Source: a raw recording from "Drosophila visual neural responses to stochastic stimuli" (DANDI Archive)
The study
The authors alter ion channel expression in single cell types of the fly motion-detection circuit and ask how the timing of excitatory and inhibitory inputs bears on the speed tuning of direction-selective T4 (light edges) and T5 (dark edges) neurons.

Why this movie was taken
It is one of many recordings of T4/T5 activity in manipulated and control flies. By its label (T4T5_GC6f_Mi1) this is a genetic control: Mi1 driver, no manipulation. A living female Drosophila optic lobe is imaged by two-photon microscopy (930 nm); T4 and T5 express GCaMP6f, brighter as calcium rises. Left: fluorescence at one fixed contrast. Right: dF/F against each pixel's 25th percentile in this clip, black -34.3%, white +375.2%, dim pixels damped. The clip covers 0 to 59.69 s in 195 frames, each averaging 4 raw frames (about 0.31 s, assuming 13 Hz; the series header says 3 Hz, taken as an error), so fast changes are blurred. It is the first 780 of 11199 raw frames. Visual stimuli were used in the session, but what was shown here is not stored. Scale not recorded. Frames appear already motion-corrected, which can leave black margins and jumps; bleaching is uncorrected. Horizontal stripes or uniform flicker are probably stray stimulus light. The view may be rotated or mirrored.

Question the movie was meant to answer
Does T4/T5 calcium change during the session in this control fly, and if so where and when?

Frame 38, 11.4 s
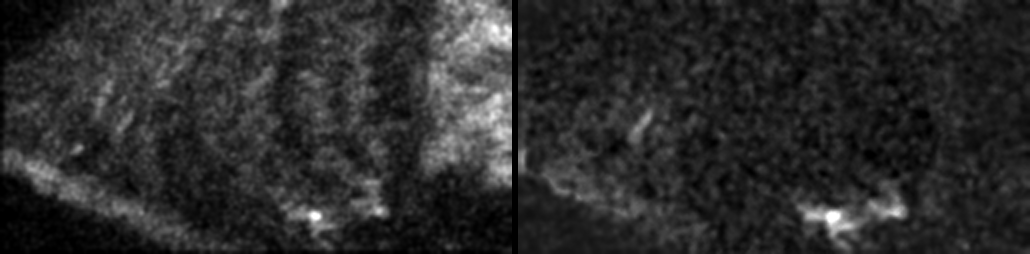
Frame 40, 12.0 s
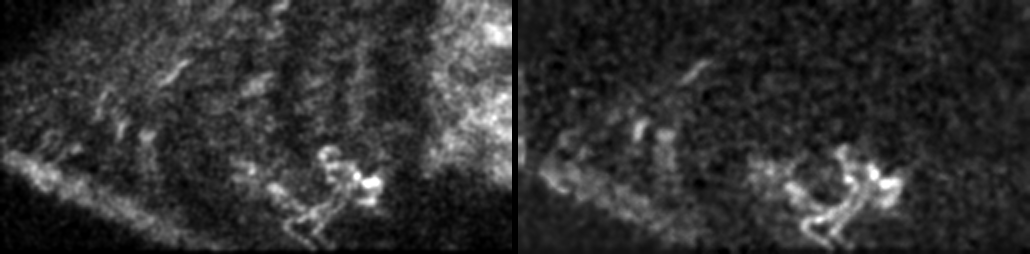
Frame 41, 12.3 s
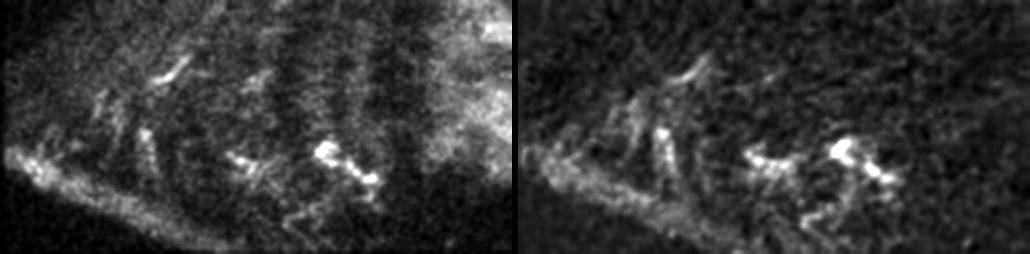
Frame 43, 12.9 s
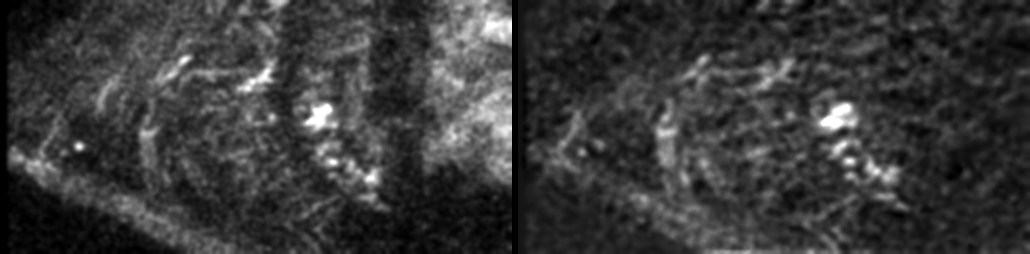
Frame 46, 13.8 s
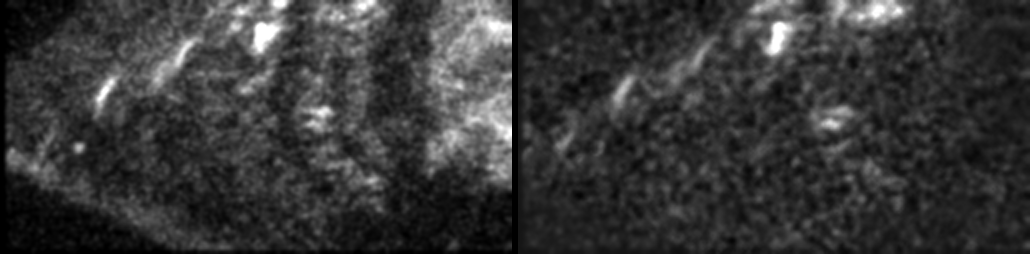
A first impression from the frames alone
A precursor at one fixed edge site appears as the screen starts to brighten, whichever way the sweep then travels. Seen: much the same spot at the neuropil edge brightens at 9-10.2 s (diffuse patch), 32.9 s (thin fibres) and 57.5-57.8 s (cluster plus fibre). Each rise comes within about 1 s of the start of the stray-light rise. In the fifth bout it fades by 59.1 s before the main wave lights the edge at 59.4 s. At 32.9 s the main wave is at the opposite, deep border, so a local sweep should not yet have reached the edge site. Known: T4 cells are described mainly as local motion detectors. Inference: some T4/T5 processes may respond to luminance onset, to the edge appearing at the screen border, or to a wide-field input. Cells with receptive fields elsewhere in the map are another option. The 32.9 s case is the weakest, because a small focus change could reveal fibres there.

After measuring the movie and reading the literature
Some fly motion-cell fibres flash before the sweep
In one control fly, a small patch and a thin fibre at the border of the imaged brain area lit up at the start of all three screen-brightening bouts filmed, about two seconds before the main wave of activity reached them, and at the start of neither of two screen-darkening bouts; only one of the three bouts had a wave running the opposite way.

T4 and T5 cells report local motion, so a crossing edge should light their terminals in map order, and in reverse order when it returns. In this control fly they mostly do: kymographs show opposite waves in bouts 1 and 3 (light) and 2 and 4 (dark). 'Light' and 'dark' are inferred from stray light; the stimulus is not stored.

What cannot be settled comes first. No test without motion, at 13 Hz, or on the rest of the recording was possible, and the source Methods could not be opened. Direction independence rests on one reversed bout.

What is seen: at one place on the lower border of the presumed lobula plate, a cluster and thin fibre brighten in 3 of 3 light bouts (from 8.9, 32.6 and 57.2-57.5 s), near the first measurable stray light and about 2 s before the main wave. In bouts 1 and 5 they fade before the wave; in bout 3 they do not fully fade. Maps match across bouts (r 0.48-0.64) and not the main wave, but the 3-5 match stays below the most extreme shifted map. Registration and stray light do not explain bouts 1 and 5; image match fell in bout 3, though other poorly matched frames lack the fibre. In 0 of 2 dark bouts is there an early rise.

Summed delays are about 4.9 s for ordinary lobula-plate pixels, as a mirrored sweep predicts; 179 of 5927 fall below 2 s, 134 in this site. But across the whole field larger early groups lie elsewhere, so the site is not unique; it is only the earliest of the main groups in bouts 1 and 5. Light sweeps give 1069 early-in-both pixels and dark sweeps 3. Two of four other usable flies show a similar imbalance at other places, and two essentially do not. These counts depend on a cut and references I chose after viewing, and on unequal baselines.

What is inferred: an ON response to light appearing after darkness, by border onset or scatter, in some T4 or T5 processes (about 50%). Full-field ON responses of T4, restrained by C2 and C3, are published (PMC13211874), as are responses to local flicker (PMC5582866). Overlapping axons with receptive fields at different screen borders would look alike here (about 33%), and something extra on the screen is possible. The reader's rise is real; 'one fixed site, whichever way the sweep travels' is wider than three events in one fly allow.

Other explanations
1) Different cells with overlapping processes or fibres of passage, each responding locally (for example one receptive field near each screen border). For: mixed timing over the field, map correlations only 0.48-0.64, axons not separable at 0.3 s and this sampling. Against: same fibre line in bouts 1, 3 and 5. About 33%; could not be tested.
2) Stimulus layout: several edges, a border flash or wrap-round, so a local field really is crossed twice. For: stimulus unknown; the rise in bout 1 precedes measurable stray light by about 0.6 s. Against: no matching early response in dark sweeps. About 11%; could not be tested.
3) Focus or registration. Against for bouts 1 and 5: normal soma match, shifts <=0.4 px, simulated shifts fail. About 2% overall, about 15% for bout 3, where the match dropped.
4) Stray light: local signal that fades while stray light climbs. <1%.
5) A wide-field neuron or off-target expression. About 3%; not testable.

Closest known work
Nearest opened: PMC13211874. T4/T5 axon terminals imaged during full-field ON/OFF flashes; C2 and C3 suppress T4 flash responses. Same: non-motion ON signal. Left as new: only that, in one fly, a place in the map shows it about 2 s before a sweeping edge's wave.
PMC8769539 (passages opened): ON/OFF edges over T4/T5 terminals with receptive-field mapping; the passages read describe no border- or onset-locked response.
PMC5582866 (passages opened): single T4/T5 respond to stationary flicker, within a few columns.
PMC6917495, PMC8371135, PMC5047565: search openings only, not opened.

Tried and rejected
Stray light and registration as causes. A simple mirrored local sweep from one receptive field (a check outliers). Noise: shifted-map null and zero quiet-window false positives, although the quiet windows are shorter and partly the same frames used for the baseline, so that check is weak. Per-pixel double-peak count not used as support: 2255 such pixels in bout 3 of the main movie, only 222 of them in the <2 s set. A check stopped with a script error on rec_15982245, before its remaining groups and rec_15982667; light counts for the latter come from a check, and it has no dark count. The lobula plate's long second response in bout 3 was not pursued.
Processing of the raw data: 4-frame averaging and 1 px smoothing blur onsets by about 0.3 s and may merge axons; they cannot make a 2 s lead. A single plane cannot follow a fibre to its cell. The dF/F baseline is not involved, as the fluorescence panel was measured. The 60 s excerpt limits the site to three light events, the last cut off at 59.7 s.

